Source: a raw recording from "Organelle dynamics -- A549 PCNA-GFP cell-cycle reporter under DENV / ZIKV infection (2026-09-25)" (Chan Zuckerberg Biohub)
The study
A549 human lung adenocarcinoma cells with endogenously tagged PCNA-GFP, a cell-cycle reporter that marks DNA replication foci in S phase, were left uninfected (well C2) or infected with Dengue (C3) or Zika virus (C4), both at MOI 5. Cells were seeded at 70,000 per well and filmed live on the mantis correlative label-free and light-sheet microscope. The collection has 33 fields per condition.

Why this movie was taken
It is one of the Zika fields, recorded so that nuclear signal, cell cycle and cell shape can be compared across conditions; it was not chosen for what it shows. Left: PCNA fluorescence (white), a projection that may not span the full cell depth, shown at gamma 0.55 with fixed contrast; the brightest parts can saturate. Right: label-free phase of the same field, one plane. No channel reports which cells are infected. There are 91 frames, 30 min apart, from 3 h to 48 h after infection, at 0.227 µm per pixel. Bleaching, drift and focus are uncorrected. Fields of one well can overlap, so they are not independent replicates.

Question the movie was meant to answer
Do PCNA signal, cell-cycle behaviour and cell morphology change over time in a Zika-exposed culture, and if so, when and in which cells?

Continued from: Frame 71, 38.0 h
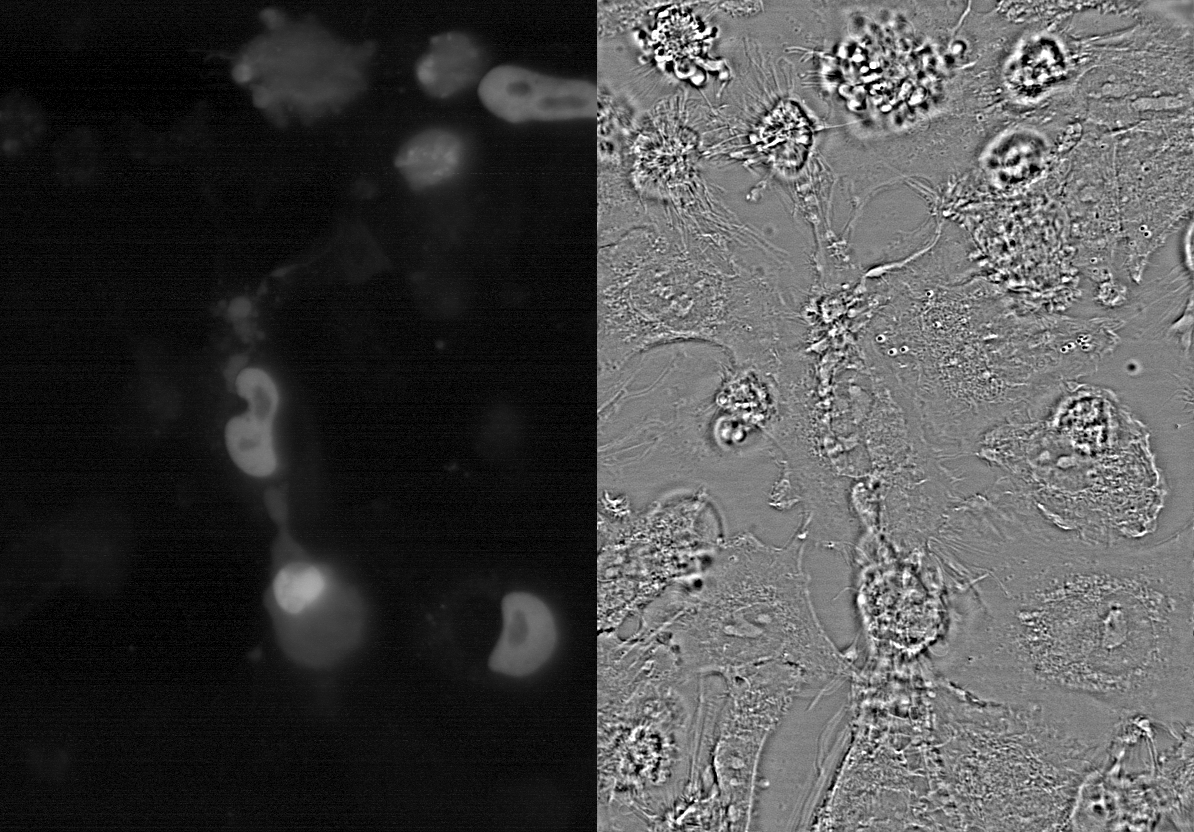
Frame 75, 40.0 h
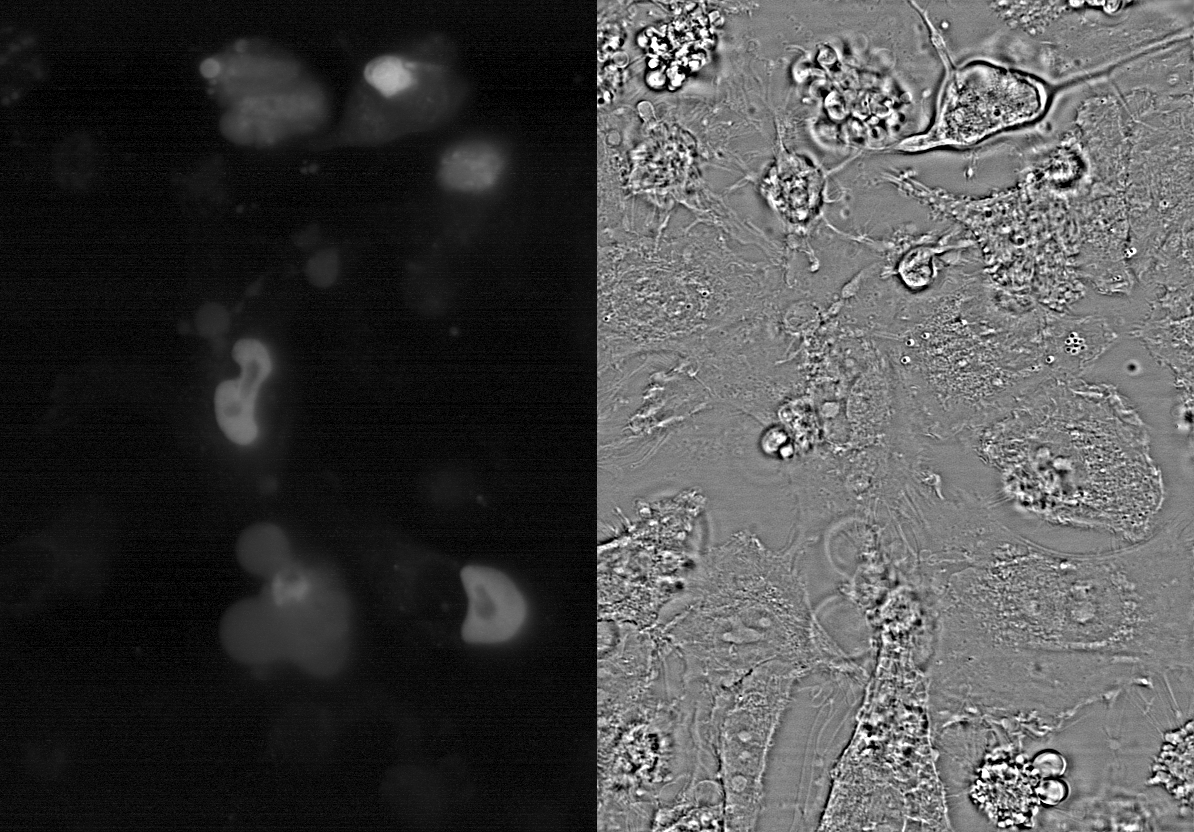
The central dying cell passes from condensed apoptosis into ballooning, most likely secondary necrosis. Through 39 h PCNA stays packed in the condensed nuclear cap. By 39.5 h the cap has shrunk to a dim remnant, and several smooth, clear membrane swellings hold diffuse PCNA. The abrupt loss suggests that the nuclear barrier failed or the condensed chromatin released its PCNA, while water entry inflated the cell. The swellings keep sharp PCNA boundaries, so their membranes still retain much of the protein. Fragments of its former process also round into PCNA-containing spheres.

Another labelled cell dies at upper right. Its elongated nucleus is smooth, with clear nucleoli, through 38.5 h; by 39 h an irregular, very bright PCNA mass has probably replaced it, inside a contracted, blebbing cell. By 40 h that cell is a smooth body with taut processes and a compact nucleus. It shows no foci beforehand, so death here is not confined to cells that have just been replicating. Zika remains possible. The notched and crescent nuclei stay smooth and confined.

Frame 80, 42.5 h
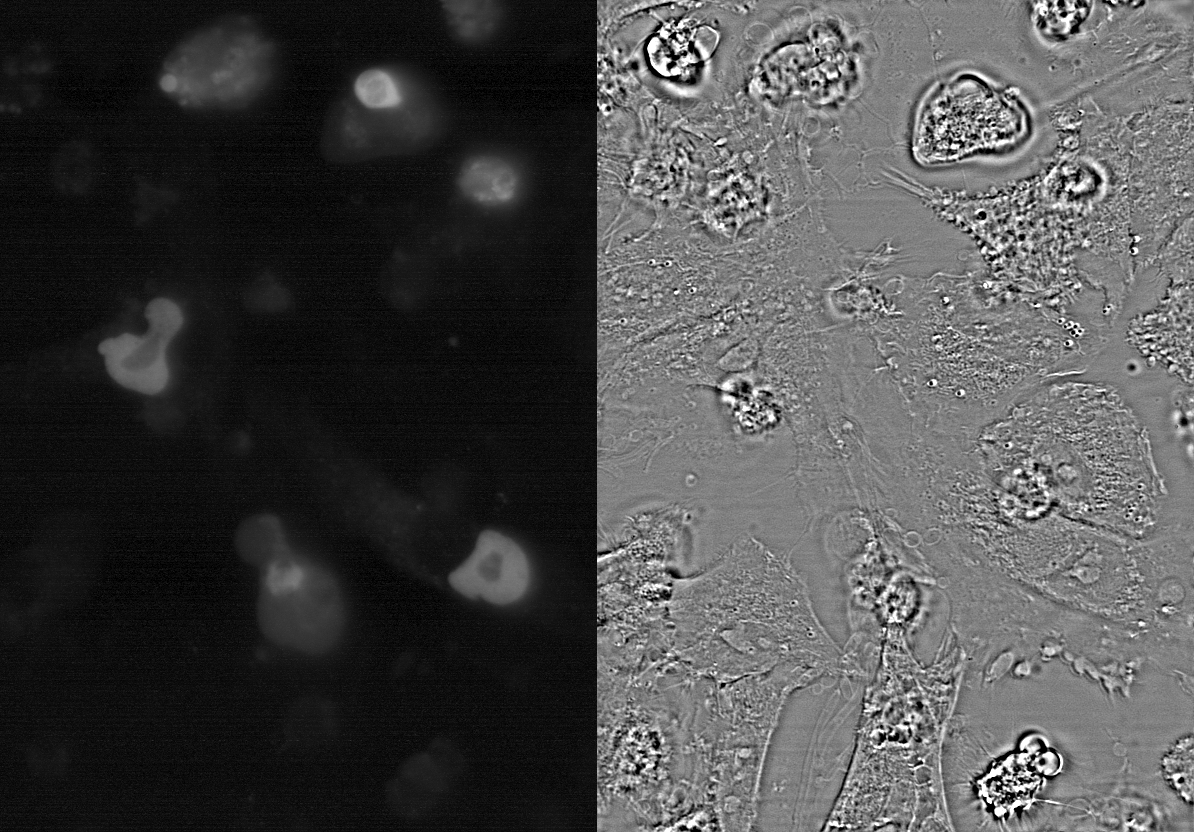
The two surviving labelled cells are moving or reshaping without replicating. The notched nucleus travels toward the upper left and folds around its PCNA-poor cleft, pushing out a small point on its leading side by 42.5 h. From 40.5 h the crescent-shaped cell shows a long process filled with dim PCNA, and its nucleus draws out a tip toward it. Both fit cytoskeletal pulling, with PCNA still well confined. These are the two daughters of the 11 h division, and neither has shown S-phase foci in the 31.5 h since. Uninfected daughters in this experiment often entered S 4–17 h after birth, though some stayed smooth for 24 h until filming ended. This suggests a prolonged G1 or cell-cycle exit, whether from stress, crowding or Zika.

Among the dead, the central cell loses one PCNA-filled balloon between 41.5 and 42 h while the others persist, so that membrane probably burst or collapsed. A nearby fragment flattens into granular debris as its PCNA dims. The upper-right dying cell withdraws its processes by about 41 h and rounds, but keeps PCNA in its compact nucleus, so it has not yet ballooned.

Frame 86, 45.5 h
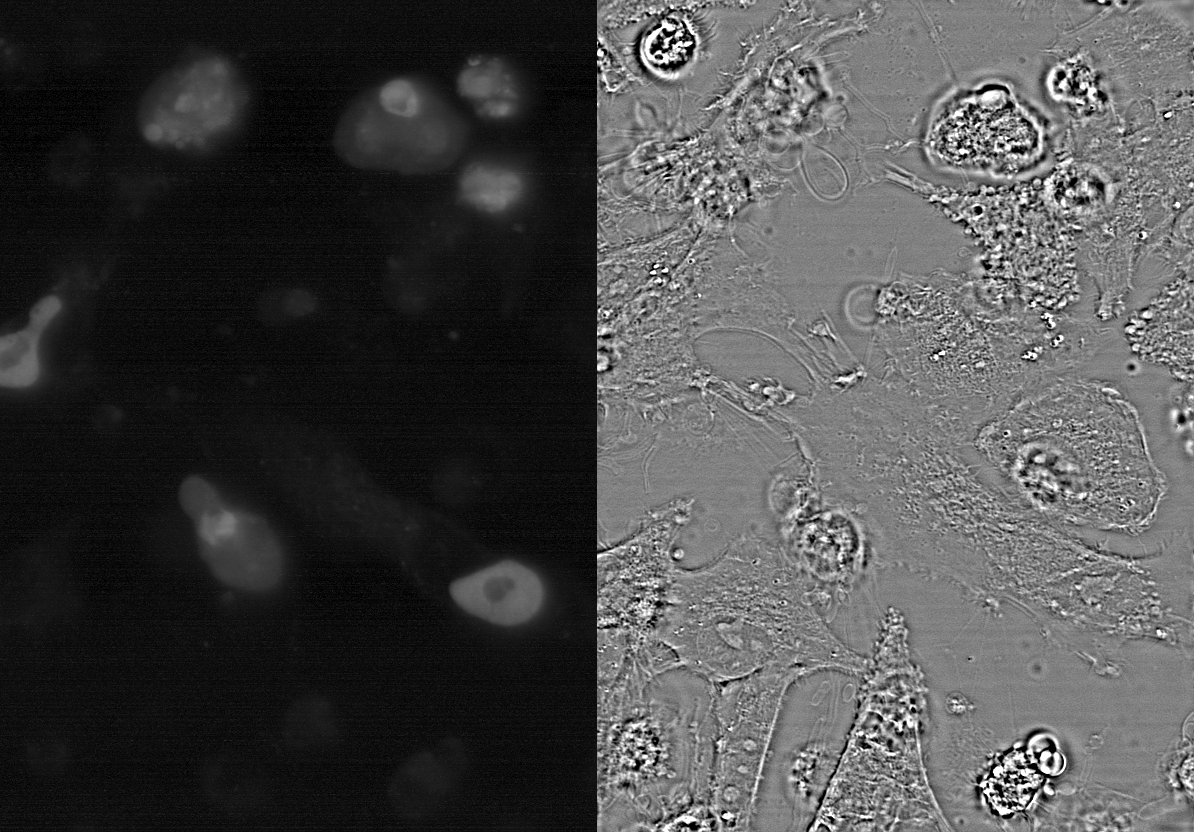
The surviving notched cell migrates toward the left edge, its nucleus partly out of view by 45.5 h. The nucleus puts out a leading finger that shortens and regrows, longest at 44.5 h, and trails a rounded lobe on a narrow neck. Its cleft becomes nearly encircled. PCNA stays smooth and confined, so this fits pulling and squeezing without rupture or S-phase entry. The crescent nucleus rounds to a teardrop, also without foci.

The upper-right dying cell begins losing nuclear containment: between 43 and 43.5 h its bright PCNA cap drops by about 40% while its cytoplasm brightens slightly, and then both change little. Probably PCNA is escaping a failing envelope or condensed chromatin, a milder version of the central cell's step at 39.5 h. The cell edge still holds PCNA.

The central corpse sits still through 45 h, then jumps toward the upper left by 45.5 h. A strand linked it to cells on that side, so a retracting process, perhaps the migrating cell's tail, probably dragged it as open substrate spread there.

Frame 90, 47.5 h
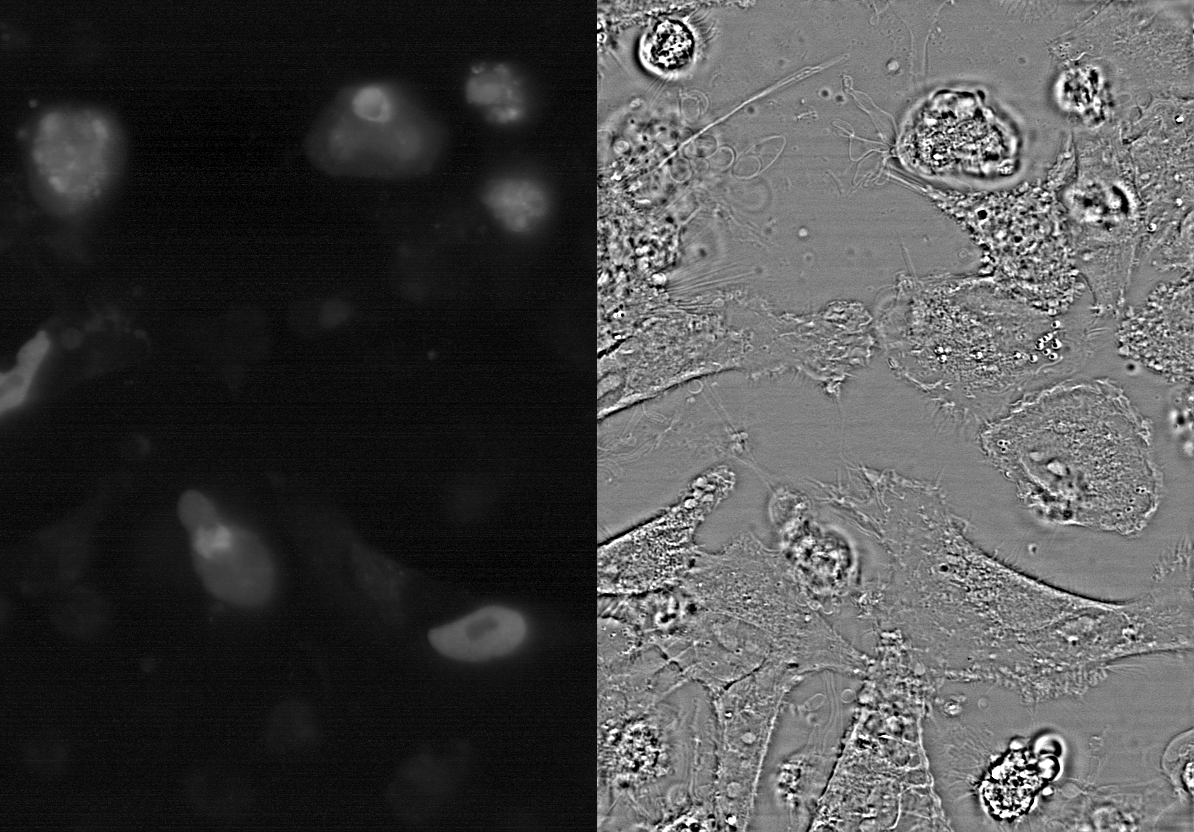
The surviving labelled cells are still motile but not replicating. The notched cell reverses course: its nucleus almost leaves view by 46.5 h, then returns as a narrow, stretched strip while a ruffling lamella extends from that side and reaches a flat neighbour by 47.5 h. The teardrop nucleus lengthens into a bean as its cell swings a broad lamella toward the central corpse. PCNA stays smooth and confined in both, so their actin-driven reshaping continues without visible rupture or S-phase entry.

The top-left corpse is swept toward the left edge, mostly after 46.5 h, as the granular cell sheet beneath it withdraws, leaving a straight fibre and membrane loops. It is probably being carried by living neighbours; engulfment is possible but unresolved. The central corpse stays put once its strand disappears by 46 h, which supports the dragging explanation.

The upper-right dying cell keeps both its bright PCNA cap and its diffuse cytoplasmic PCNA, so containment failure has stalled rather than progressed to ballooning.

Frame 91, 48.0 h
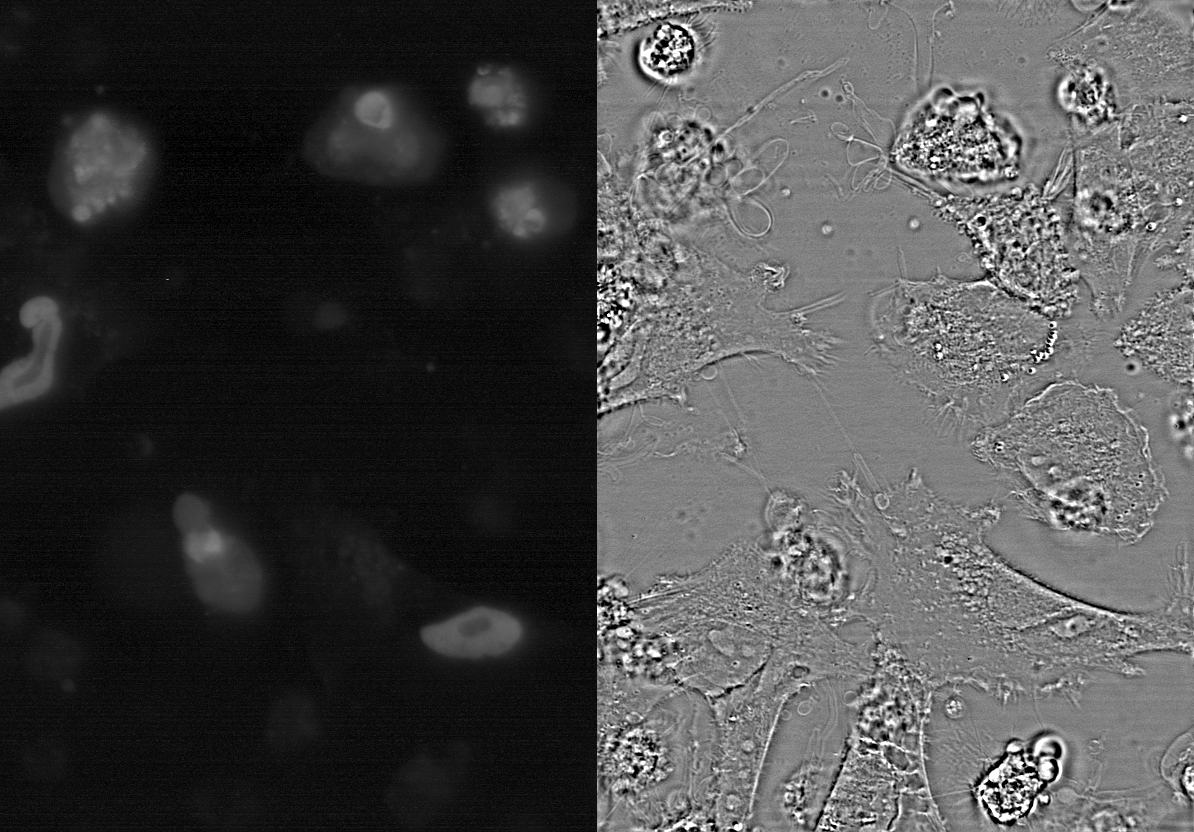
The notched cell has lost its forward hold while its nucleus goes on bending. The lamella that had reached the flat neighbour pulls back by 48 h, leaving thin fibres pointing toward that cell, which look like retraction fibres. Its nucleus changes from a strip to a hook, with a rounded lobe folded over at the inner end and a long PCNA-poor groove between two limbs. Shifting actomyosin tension probably folds it, and smooth, confined PCNA argues against rupture or S phase. The bean-shaped nucleus also stays smooth, drawing its end into a blunter point.

At the lower left, an unlabelled granular cell withdraws its stout process within half an hour, so the motile cells keep exchanging protrusion for retraction.

The top-left corpse moves back inward and is now a distinct round body among membrane loops, so its leftward sweep was reversible tethered movement and engulfment looks less likely. The upper-right dying cell remains stalled. Filming ends with no labelled nucleus clearly replicating, several labelled cells dead, and Zika's role unresolved.

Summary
PCNA clamps DNA polymerases onto the template, so it is smooth in G1 and G2 nuclei, forms foci in S phase, and spreads through the cell when the envelope opens. Early on, the culture cycled. One labelled cell replicated from 3 h, showed late-S clusters at 7–8.5 h, opened its envelope by 10.5 h and was in cytokinesis at 11 h. Its daughters re-imported PCNA within half an hour. Another labelled cell divided by 15.5 h, and unlabelled cells divided too.

The central cell, in G1 from at least 3 h, entered S phase at 20.5 h and kept foci until 35.5 h. It lost them by 36 h, collapsed by 37 h and ballooned at 39.5 h. A top-edge cell lost its last S-phase foci at 13 h, stayed smooth in an apparent G2 for about 20 h and died at 33 h without dividing. Three other labelled cells died: the probable 15.5 h sisters by 27.5 and 29 h, and one at 39 h. Most deaths resembled apoptosis, some probably followed by secondary lysis. Unlabelled cells died from 14 h, with a cluster at 34–38 h. The two 11 h daughters survived, motile, but showed no S phase in 37 h, and the cell sheet had opened into gaps.

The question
Partly. Within this field all three features change. Labelled cells replicate and divide before about 16 h (3, 8, 11, 13 and 15.5 h). After that, only one clearly enters S phase (20.5 h), none divides, and no labelled nucleus shows foci after 36 h. Death starts among unlabelled cells at 14 h and reaches labelled cells from 27.5 h (27.5, 29, 33, 37 and 39 h). Nuclei also become notched or crescent-shaped, often reversibly (21.5–48 h). In three uninfected fields, labelled cells kept replicating and dividing after 16 h, and the only clear labelled death noticed came at 48 h; a second Zika field also accumulated many dying cells from about 27 h, although its labelled cells still replicated. So the deaths fit an effect of exposure, and the labelled cells' failure to cycle is less consistent. There is no complete block: an unlabelled cell divided at 32.5 h. Few labelled cells and one well per condition limit this, and no change in a given cell can be attributed to Zika because infection is unmarked. Lobed nuclei occur in uninfected cells too.

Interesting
1. The top-edge cell spent about 20 h between losing S-phase foci and dying, with a very large smooth nucleus; uninfected cells took about 2.5–6.5 h to reach mitosis. This could be a G2 checkpoint hold, from DNA damage or infection, or cell-cycle exit. The timing is clear, although part of the nucleus lay outside the frame early on; the cause is a guess. Test with γH2AX, cyclin B1 and viral antigen staining, and with CHK1 or WEE1 inhibitors.

2. One post-mitotic nucleus lost PCNA confinement at 22 h and regained it by 26 h, then the cell died by 29 h. This could be rupture and repair of a badly reassembled envelope, or a temporary import failure. The loss and recovery are clear; the cause is uncertain. Test with an NLS reporter, tagged BAF or CHMP4B, and viral antigen staining.

3. The central cell's S phase lasted about 15 h, within the uninfected range of about 11–15 h or more, so it was not clearly slow. But its foci faded without the coarse late-S clusters seen in uninfected nuclei, and it collapsed an hour later. Late replication may have failed, or S phase may simply have ended between frames. An uninfected replicating cell also collapsed at 48 h, so the link to Zika is weak. Test with EdU, γH2AX and a caspase reporter, against uninfected cells.

